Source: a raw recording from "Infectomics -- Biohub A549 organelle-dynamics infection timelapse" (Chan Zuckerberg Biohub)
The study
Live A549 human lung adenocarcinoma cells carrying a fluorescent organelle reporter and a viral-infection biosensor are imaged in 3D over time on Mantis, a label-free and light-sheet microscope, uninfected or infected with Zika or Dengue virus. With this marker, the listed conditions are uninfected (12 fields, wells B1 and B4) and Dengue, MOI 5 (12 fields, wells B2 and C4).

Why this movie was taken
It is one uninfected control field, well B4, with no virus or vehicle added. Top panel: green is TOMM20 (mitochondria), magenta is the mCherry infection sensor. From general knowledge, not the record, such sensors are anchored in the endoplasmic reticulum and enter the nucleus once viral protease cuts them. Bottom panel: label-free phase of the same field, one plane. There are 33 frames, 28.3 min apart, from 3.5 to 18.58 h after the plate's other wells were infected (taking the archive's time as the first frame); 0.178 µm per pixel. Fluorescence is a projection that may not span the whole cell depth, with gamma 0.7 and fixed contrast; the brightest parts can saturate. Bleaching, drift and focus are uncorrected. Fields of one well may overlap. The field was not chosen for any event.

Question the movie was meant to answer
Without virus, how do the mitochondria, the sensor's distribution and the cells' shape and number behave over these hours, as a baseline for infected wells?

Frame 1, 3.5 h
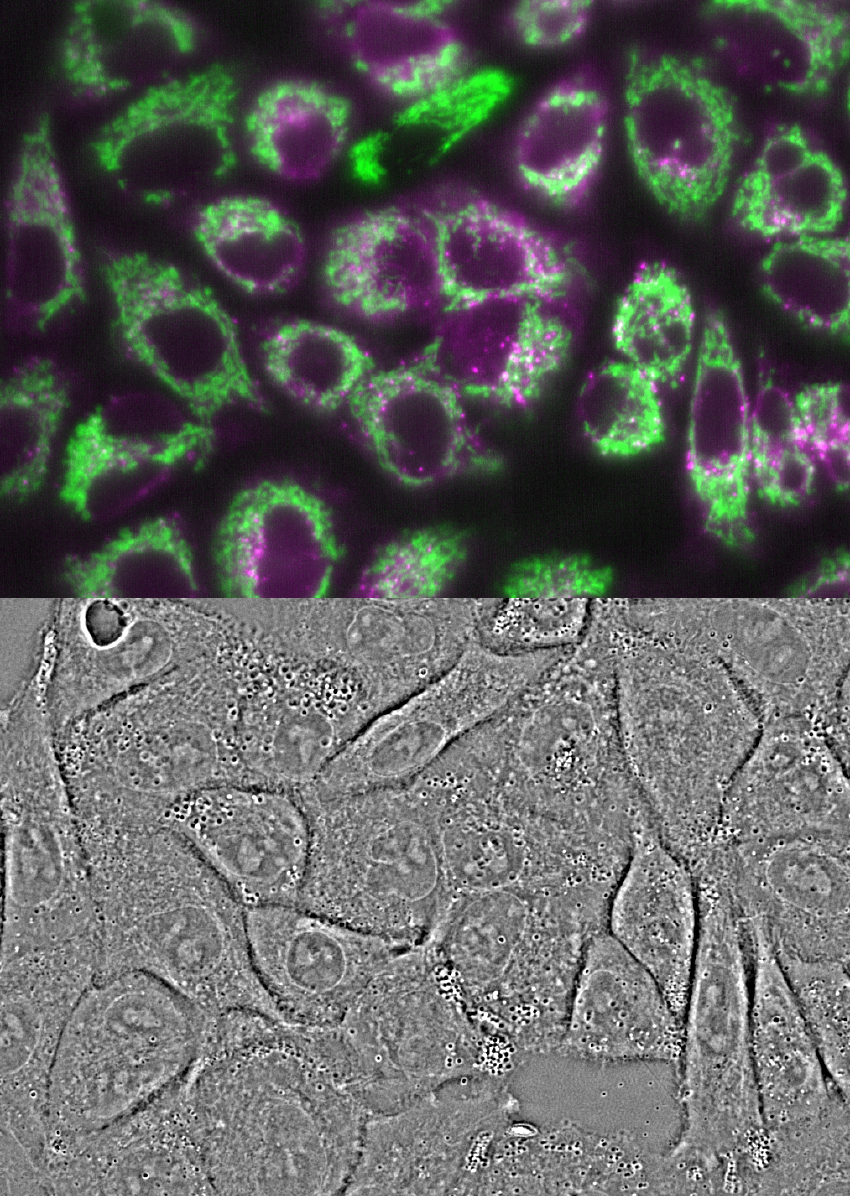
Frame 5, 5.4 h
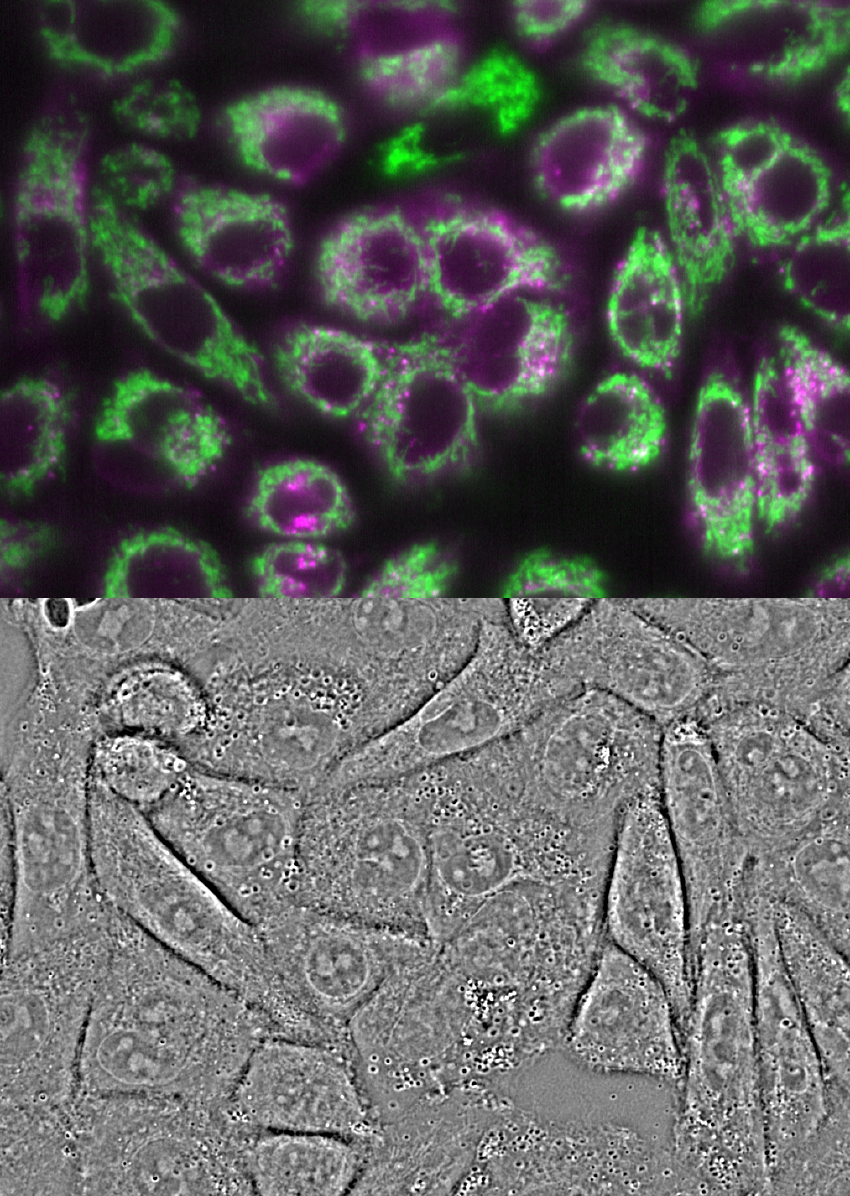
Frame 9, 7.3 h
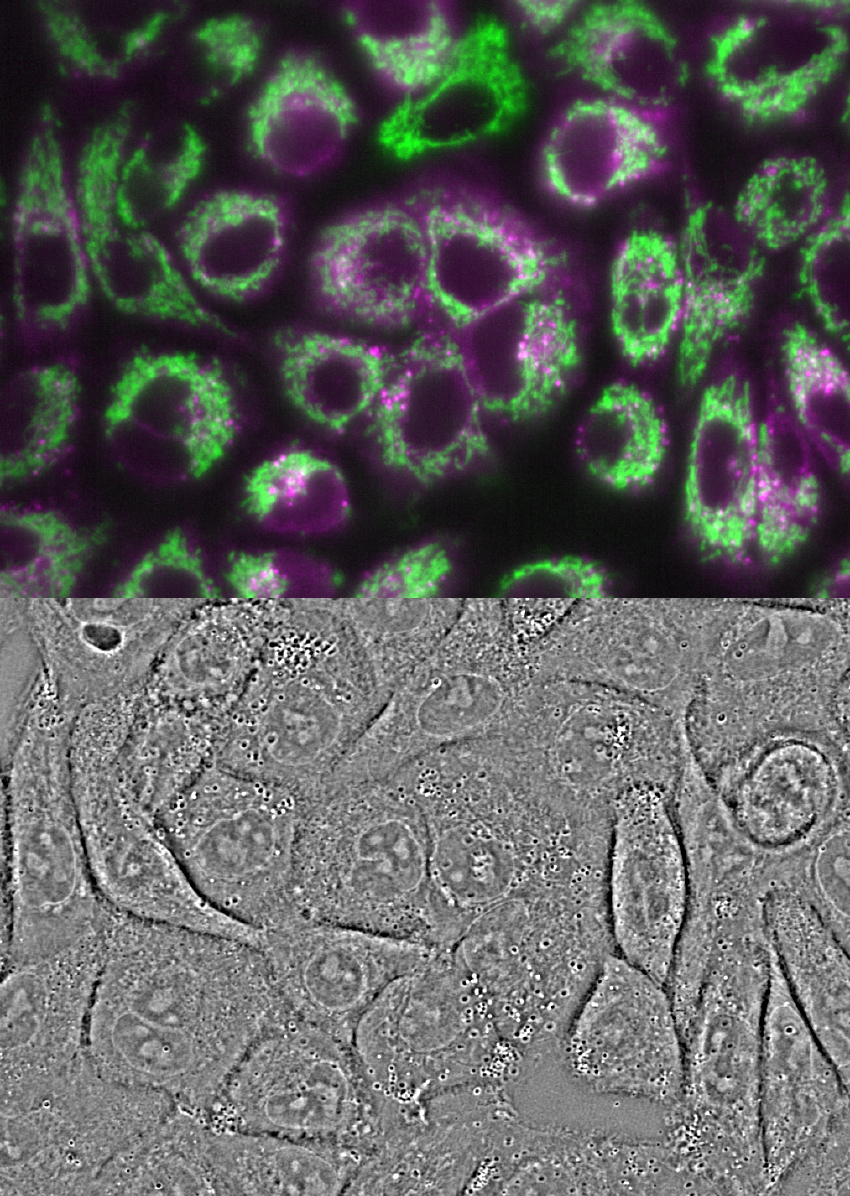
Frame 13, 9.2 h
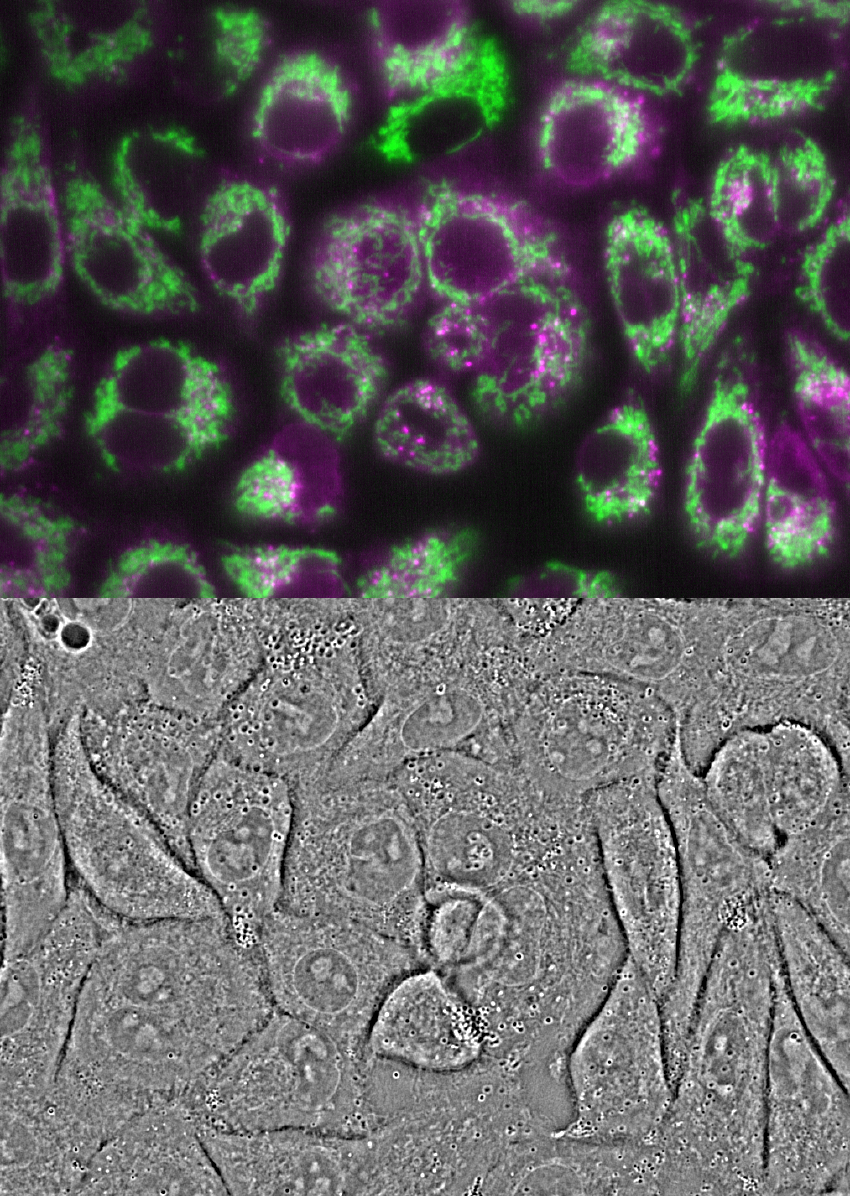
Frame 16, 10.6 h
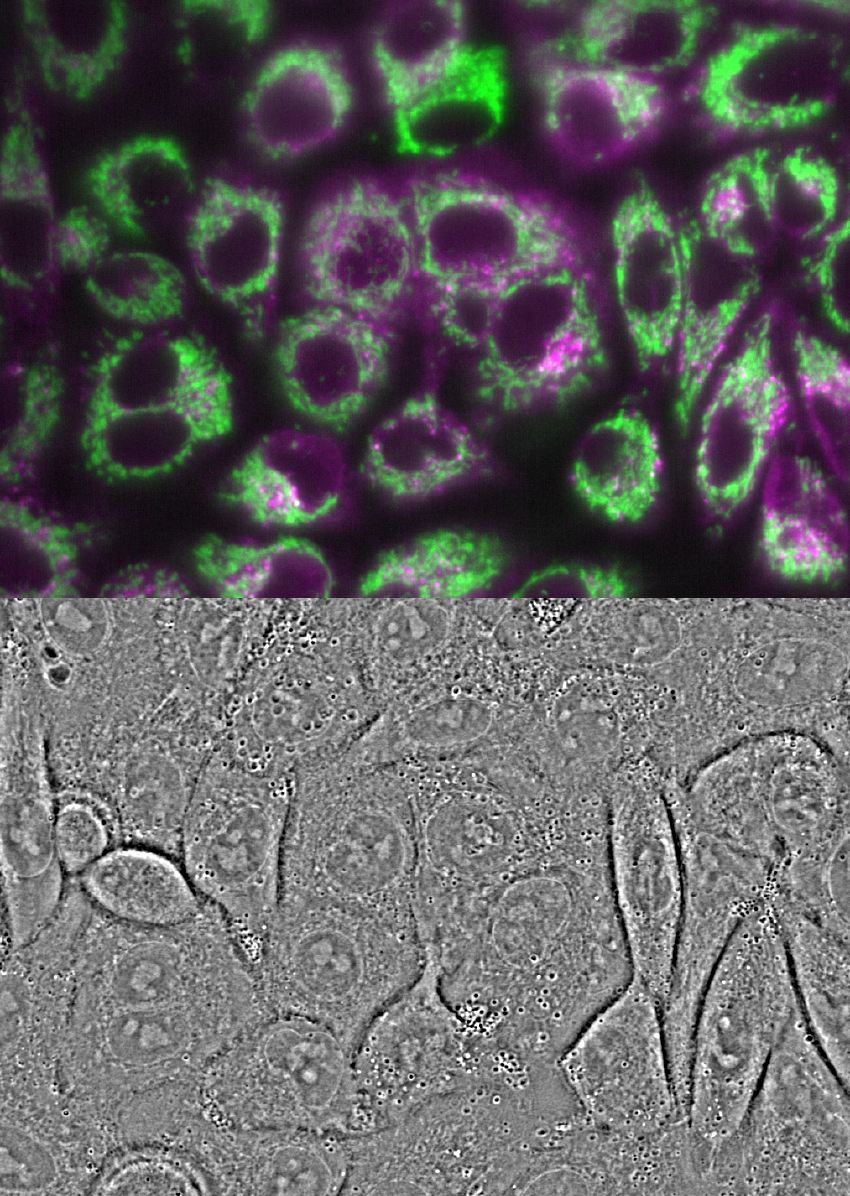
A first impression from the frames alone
Nuclear-area sensor signal rises to cytoplasmic level and then clears without virus. Seen: after the 5.4 h division, the upper daughter shows a smooth sensor haze over its nucleus. It rises to roughly its own cytoplasmic level by 10.1 h, about halves by 10.6 h and is dark by 12 to 12.5 h. Established: a flaviviral-protease sensor should not accumulate in nuclei here. Inference: overlying ER in a thick small cell moves away as it flattens. Less likely, soluble mCherry is trapped when the envelope reforms and is then exported or degraded. The half-hour drop argues for geometry, but either way it resembles a transient false positive that a single-time threshold could score as infection.

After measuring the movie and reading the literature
Nuclear sensor haze mostly reflects imaging depth
In one uninfected cell the infection sensor seemed to peak and then halve over the nucleus hours after division, but the peak is a single frame shared with 3 of 8 neighbouring nuclei that could be checked, and the later haze covers only part of the nucleus, which fits cell material above or below it better than sensor inside it.

What could not be tested comes first: these are projections that may miss part of the cell depth, with no z-slices, so whether sensor was inside this nucleus cannot be settled. A projection of varying depth could itself have produced the main feature. Everything below concerns one daughter cell.

Seen: after dividing near 5.4 h the daughter shows smooth sensor haze over its nucleus. It reads 0.091, 0.163 and 0.084 in frames 14, 15 and 16. So the 10.1 h "peak" is one frame, not the top of a rise. The mother's nuclear area was already 0.13-0.15 before mitosis, and the daughter's 0.145-0.17 just after.

In that same frame 3 of 8 testable control nuclei also jump, 1.47- to 1.63-fold, and 5 of 8 do not. All three are nearby cells. It is the only frame in which more than one tracked nucleus passes the threshold. Mitochondria appear over two of the three, while phase drift stays below one pixel. I read this as a local change in sampled depth. Against it, mitochondrial signal did not rise measurably over the target or the third neighbour, overall sharpness was not unusual at that frame, and neither of two other sensor-bearing uninfected movies shows a shared spike. Chance movement in several cells is therefore less likely, not excluded.

In the next four frames (10.6-12.0 h) phase shows a complete nuclear outline, but only part is dark; haze within the same outline is 1.6-2.6 times brighter. Soluble protein should spread through a nucleus (established), so ER-bearing cytoplasm above or below it, or a tilted nucleus, fits better (inference). Haze partly returns at 15.3-17.2 h with no division.

One measurement corrected me. Between frames 11-14 and 16-19 the target fell to 0.69 of its level, more than all 8 controls (0.73-1.03, median 0.89). Bleaching or field-wide decline is not enough: something in this cell changed. Reshaping, as the first reader proposed, is the simplest cause; loss of a small nuclear pool is the alternative, since the early haze was smooth.

In the Dengue movie ten of ten chosen bright nuclei were 2.7-12 times their surroundings, quite unlike this haze. A threshold near a nucleus-to-cytoplasm ratio of one might still miscall this cell; I did not test any classifier. The sensor-free well is dark.

Out-of-focus nuclear background in resting cells is already stated for a similar ER-anchored sensor (PMC11203561), and FlavER saw no translocation in mock cells (PMC9640912). What remains is an example of that background varying between frames, useful as a caution rather than a finding.

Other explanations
1. Small soluble mCherry pool trapped at nuclear reformation, then exported or degraded: about 8%. For: smooth haze in f5-13, and a fall larger than in 8 of 8 controls. Against: no clear rise over the mother, one-frame jump at f15, part-nucleus pattern in f16-19, partial return at f26-30.
2. Virus-independent cleavage with nuclear entry: about 2%. Against: real entry in Dengue is bright, uniform and well above the cytoplasm.
3. The cell's own flattening, turning of the nucleus, or ER and mitochondria moving aside, without any depth shift: the first reader's version. Likely contributes to f16-19 darkening; does not explain the same-frame neighbours. Coincidence of separate cell movements at f15 is not excluded, about 5%.
4. Bleaching: minor; controls fell to a median 0.89 over the same interval. Autofluorescence or bleed-through: not the main source, the sensor-free well is near black.

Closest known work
Nearest: PMC11203561 (opened by keyword), an ER-anchored nucleus-translocating SARS-CoV-2 protease sensor; it says confocal imaging lowers nuclear background in resting cells by suppressing out-of-focus fluorescence. Same: resting-cell nuclear signal from out-of-focus material. Differs: other virus and sensor, no time-course or division. Left as new: only a single-cell example of that background changing between frames.
PMC9640912 (opened by keyword): FlavER, ER-anchored flavivirus protease reporter, filmed every 20 min; translocation in Dengue-infected, not mock, U2OS cells, scored as nuclear reporter/ER ratio. Same reporter class; no transient mock haze in the passages read.
PMC12336820 (opened by keyword): later FlavER work; no such haze in the passages read.

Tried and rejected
Control nuclei tracked by mitochondria-free minima drifted into gaps; discarded. A global defocus at f15: no outlier in green sharpness, rejected. My first draft said the slow decline was simply field-wide, from unequal time windows; matched windows went against it and the claim is withdrawn. My first draft also counted 3 of 10; only 8 were testable. Target fluctuations follow N2 (rho 0.77 without f15) and N9 (0.52), more weakly N1, N4b, N8 (0.30-0.41), and not N4a, N5, N6; neighbours were not chosen at random. The sister is cut by the edge and was not measured.

